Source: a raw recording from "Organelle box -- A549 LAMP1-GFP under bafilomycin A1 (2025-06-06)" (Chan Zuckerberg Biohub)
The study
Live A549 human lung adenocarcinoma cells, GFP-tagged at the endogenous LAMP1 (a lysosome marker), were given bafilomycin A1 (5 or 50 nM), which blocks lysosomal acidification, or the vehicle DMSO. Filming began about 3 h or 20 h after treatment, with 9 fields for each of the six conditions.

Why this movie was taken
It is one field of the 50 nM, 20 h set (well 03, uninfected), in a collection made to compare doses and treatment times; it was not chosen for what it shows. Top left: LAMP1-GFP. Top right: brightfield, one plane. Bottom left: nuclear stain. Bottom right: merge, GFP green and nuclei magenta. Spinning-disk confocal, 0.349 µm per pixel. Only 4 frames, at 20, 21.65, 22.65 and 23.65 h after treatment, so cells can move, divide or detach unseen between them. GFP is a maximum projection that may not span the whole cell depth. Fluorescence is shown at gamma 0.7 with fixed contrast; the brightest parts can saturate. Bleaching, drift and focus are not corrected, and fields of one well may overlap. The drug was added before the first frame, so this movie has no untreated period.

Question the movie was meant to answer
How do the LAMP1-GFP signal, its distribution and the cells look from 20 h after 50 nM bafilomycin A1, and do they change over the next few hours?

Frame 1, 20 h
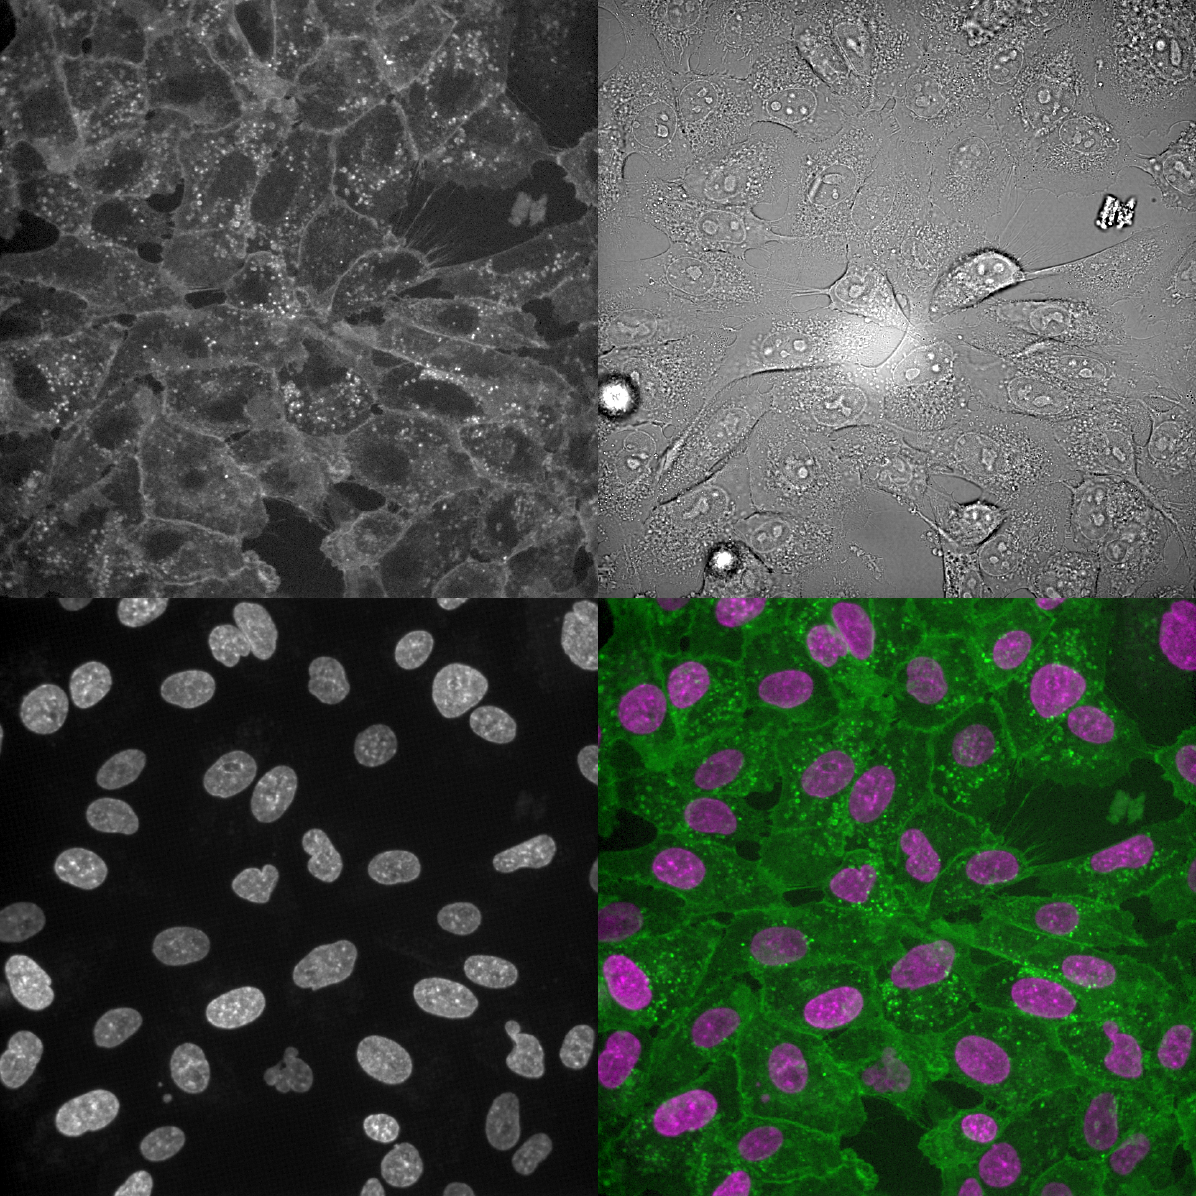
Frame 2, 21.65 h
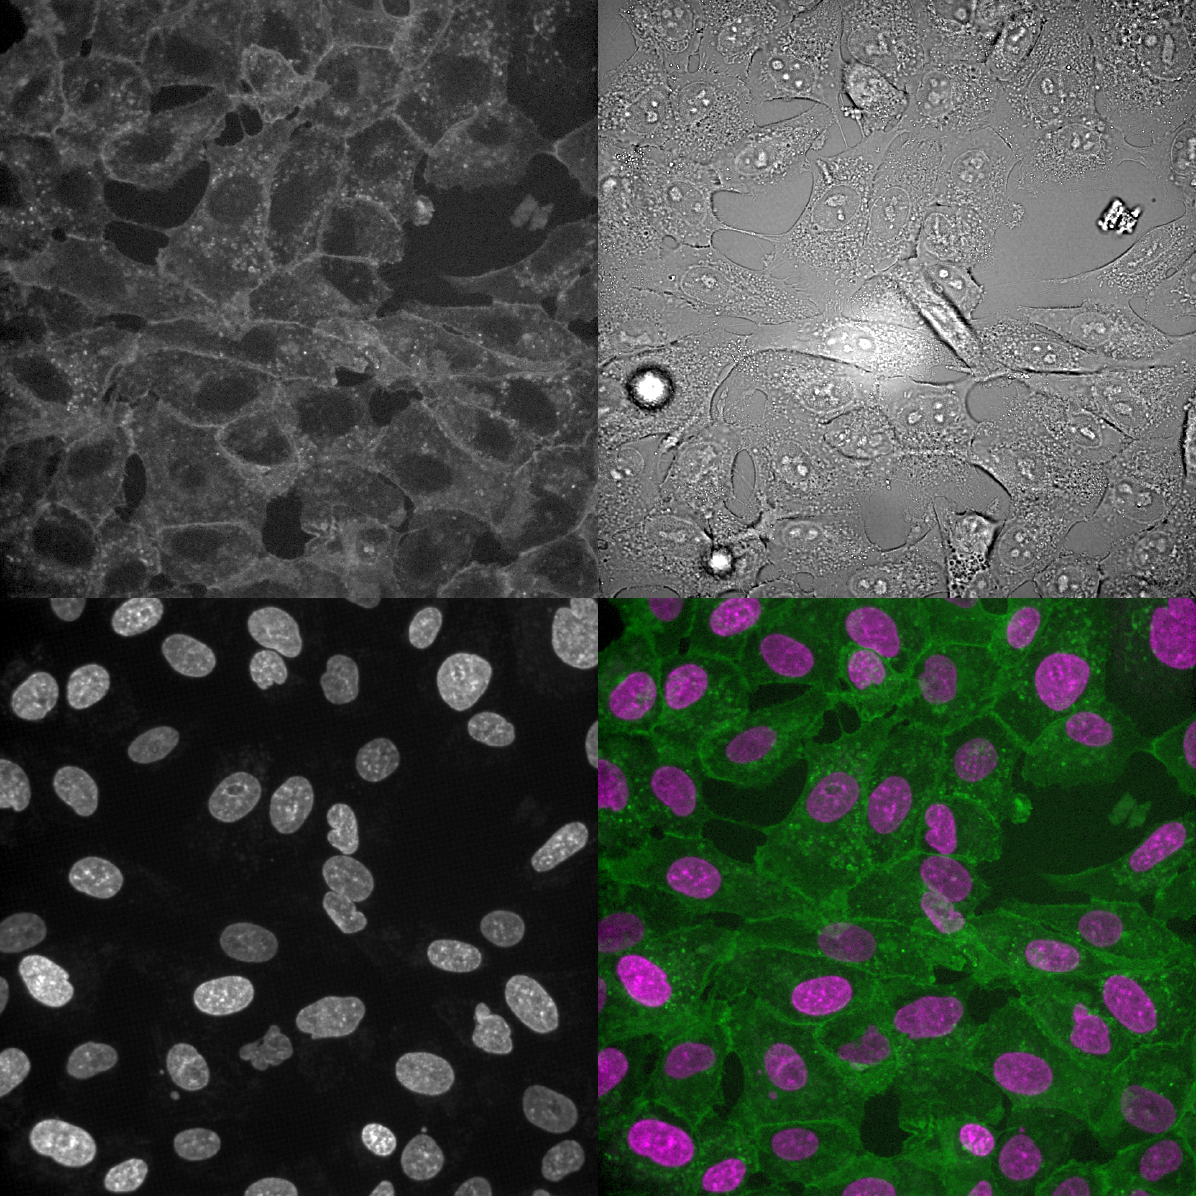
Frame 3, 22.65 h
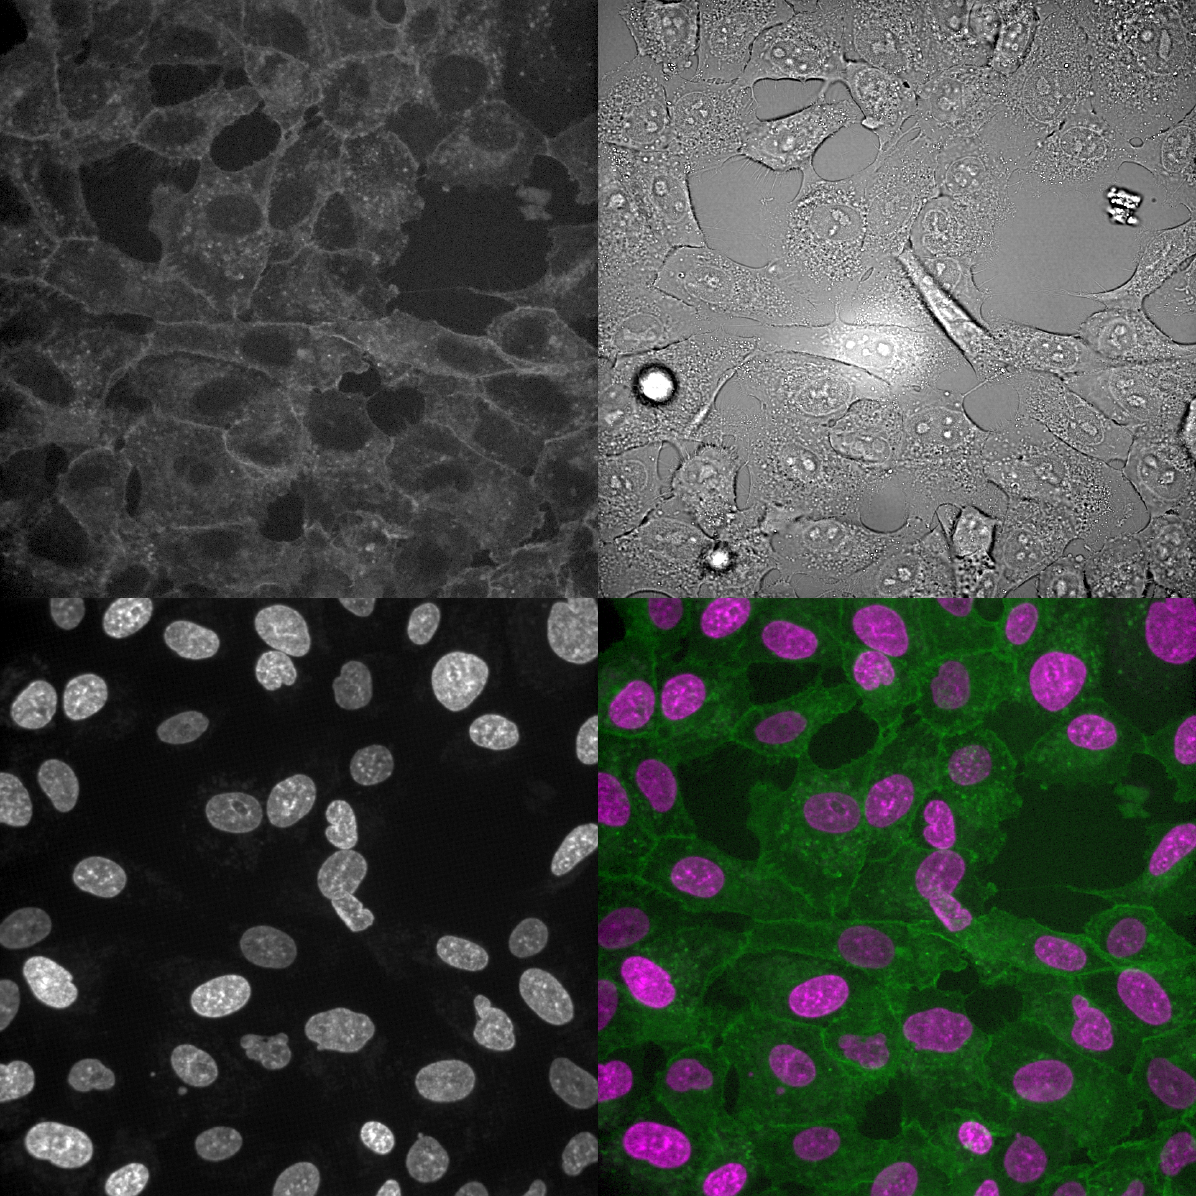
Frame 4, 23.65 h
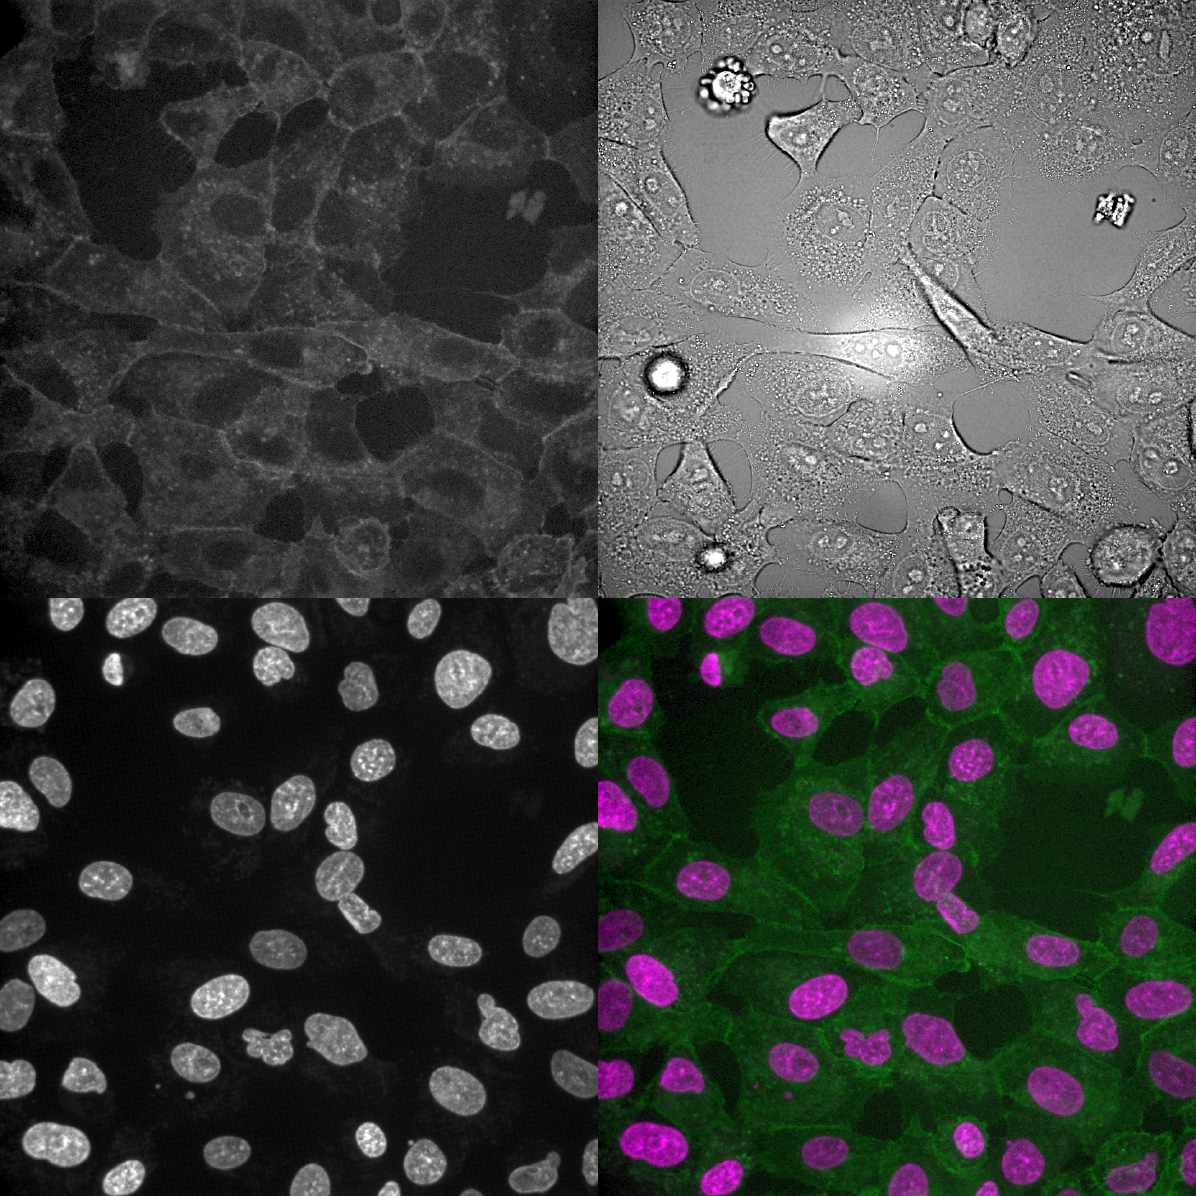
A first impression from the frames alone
A sizeable LAMP1 pool at or near the plasma membrane after 20 h of V-ATPase block. Seen: LAMP1 outlines borders, retraction-fibre-like strands and a tether, while puncta are scattered rather than packed beside the nucleus. The earlier notes report that vehicle puncta are more perinuclear and about twice as prominent, that 50 nM at 3 h looks like vehicle, and that 5 nM at 20 h looks like this field. Known: LAMP1 at steady state is mainly lysosomal, with a small surface pool. Inference: long loss of acidification may shift the steady state toward the surface, through slowed endosomal delivery or more lysosome exocytosis. Each comparison rests on one well and cell density differs.

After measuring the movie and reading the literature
More LAMP1 at cell edges after long bafilomycin
In wells given a drug that stops lysosomes acidifying 20 hours earlier, lung cancer cells showed about one and a half times more of the lysosome protein LAMP1 along their thin edges than cells in vehicle wells, with dimmer lysosome spots; surface location and cause were not tested, and the same drug is already reported to raise surface LAMP1 in mouse cells.

What is missing comes first. There is no label for surface LAMP1, only one well per condition, and an unknown projection depth. So these images can show more LAMP1 at thin cell edges in particular wells; they cannot prove that it is on the surface, that the drug put it there, or by which route.

LAMP1 normally sits mostly in lysosomes, with some passing through the plasma membrane. In the main movie LAMP1-GFP draws cell borders throughout, marks fine fibres at the free edge in frame 1 and a tether in frames 3-4. Nuclei stay dark, so this is unlikely to be soluble GFP. Vehicle cells also show labelled edges and fibres, so the pool itself is not drug-specific. The question is the amount.

Borders add two cells and vertical membranes together, and my two attempts to measure them failed or were weak. I therefore used thin free-edge lamellae without puncta or nuclei. In 20 h drug fields 76 of 80 cells exceeded the DMSO median, against 17 of 34 DMSO cells and 8 of 28 after 50 nM for 3 h. Field medians were 0.084-0.103, 0.060-0.062 and 0.051-0.053. The difference holds far from nuclei and in frame 2, and in a sparse 5 nM field matched in cover to DMSO. Puncta in the same fields were dimmer (about 0.09 against 0.15), so a simple gain difference cannot explain it.

Against this, distributions overlap: in the main field only 8 of 17 cells pass the DMSO 90th percentile. The strictest mask narrows the gap to 0.064 against 0.052. The 50 nM 3 h well sits below DMSO, so wells may differ for other reasons. Puncta scatter overlaps with one vehicle field.

A maximum projection takes the brightest slice rather than a sum, so cell height alone should add little. A stack centred lower could still favour lamella over lysosomes. Nuclear sharpness matched in most fields but does not test GFP depth. Later frames fade everywhere and many control cells round up, so they are not compared.

The record mentions no surface effect. The nearest paper opened, PMC13534531, reports that bafilomycin at 1 uM for 2 h raises surface Lamp1 in mouse fibroblasts, as does loss of V-ATPase assembly factors, the Wdr7 case needing Syt7 or Vamp7. Arl8b loss shows a rise by recycling instead.

My conclusion: a 1.4-1.7-fold edge enrichment in two 20 h drug wells, probably (0.7) a drug effect, and a new case of a known one. What is left as new is the low dose and the apparent delay. Surface antibody over a time course in replicate, density-matched wells, with Syt7 loss, would decide.

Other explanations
1. Baseline surface pool of the tagged line only (tag position not stated; a cytosolic tag could weaken sorting). For: vehicle edges and fibres are labelled. Against as the whole story: 20 h drug exceeds vehicle. 0.1; likely for the baseline part.
2. Density, overlap or thicker lamellae. For: 50 nM 20 h fields hold about twice the nuclei (43-44 against 19-26); thickness not measured. Against: measured at free edges, holds beyond 10.5 um from nuclei, and in the sparse 5 nM field. 0.1.
3. Well, exposure, focus or projection range. For: one well per condition; 50 nM 3 h sits below DMSO; a stack centred lower would favour lamella over lysosomes. Against: puncta and edges move in opposite directions; two wells agree; nuclear edge sharpness is alike in 20 h drug (0.154-0.162) and DMSO 20 h (0.159) or 50 nM 3 h (0.157), though DMSO 3 h is softer (0.141). Nuclear sharpness does not test GFP z-range. 0.1.
4. Small peripheral vesicles or LAMP1 held in ER/Golgi. Against: fibres and crisp borders. Not excluded for the diffuse haze.
5. Autofluorescence: no untagged control; unlikely given the border and fibre pattern.
6. Increase during filming: not supported; edge signal and puncta fade in treated and control fields. Many vehicle and 50 nM 3 h cells round up by frames 3-4, so late frames are not comparable.

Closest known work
Nearest: PMC13534531 (opened, passages read; figure not viewed). Bafilomycin A1 (1 uM, 2 h) and loss of the V-ATPase assembly factors Wdr7 or Dmxl1/2 strongly raise cell-surface Lamp1 in MEFs by surface staining; in the Wdr7 case this needs Syt7 or Vamp7. Same: drug and direction. Left as new: A549, endogenous tag in live cells, 5-50 nM, seen at 20 h but not with 50 nM at 3 h.
PMC5893592 (opened, passages): bafilomycin or chloroquine causes ATP release in RPE cells and astrocytes; surface LAMP1 rise shown for poly(I:C) and ML-SA1, not bafilomycin.
PMC13193097 (opened, passages): Arl8b loss raises surface LAMP1 by Rab11a recycling without more exocytosis; AP-3 loss missorts. A route alternative, no V-ATPase block in passages read.
PMC12563051 (opened, passages): in HeLa and A549 bafilomycin slows EGFR endosomal passage; no surface LAMP1 in passages read.
PMC5703614 (opened, passages): V-ATPase inhibition for 24-48 h increases LAMP1 signal and blocks transferrin receptor recycling in PC-3; no LAMP1 surface gain in passages read.
PMC11435809 (opened, passages): 5 nM for 48 h in TZM-bl raises intensity of LAMP1-positive structures, opposite to the dimmer puncta here.

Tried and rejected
Sato ridge detection of junctions followed puncta chains in vehicle cells and was discarded. Directional line-opening also picked up packed puncta; outside packed zones line height was 0.029-0.045 in 20 h drug and 0.025-0.027 in others, right direction but weak; line-to-puncta sums barely separated. Puncta distance to nucleus and polarity gave partial overlap with vehicle. Otsu masks fail in late frames of fields whose cells round up (cell fraction 0.88-0.90), and in frame 2 of 50 nM 3 h (0.90, 5 cells), so frame 1 carries the claim. Per-cell p values were dropped as evidence because cells of one well are not independent.

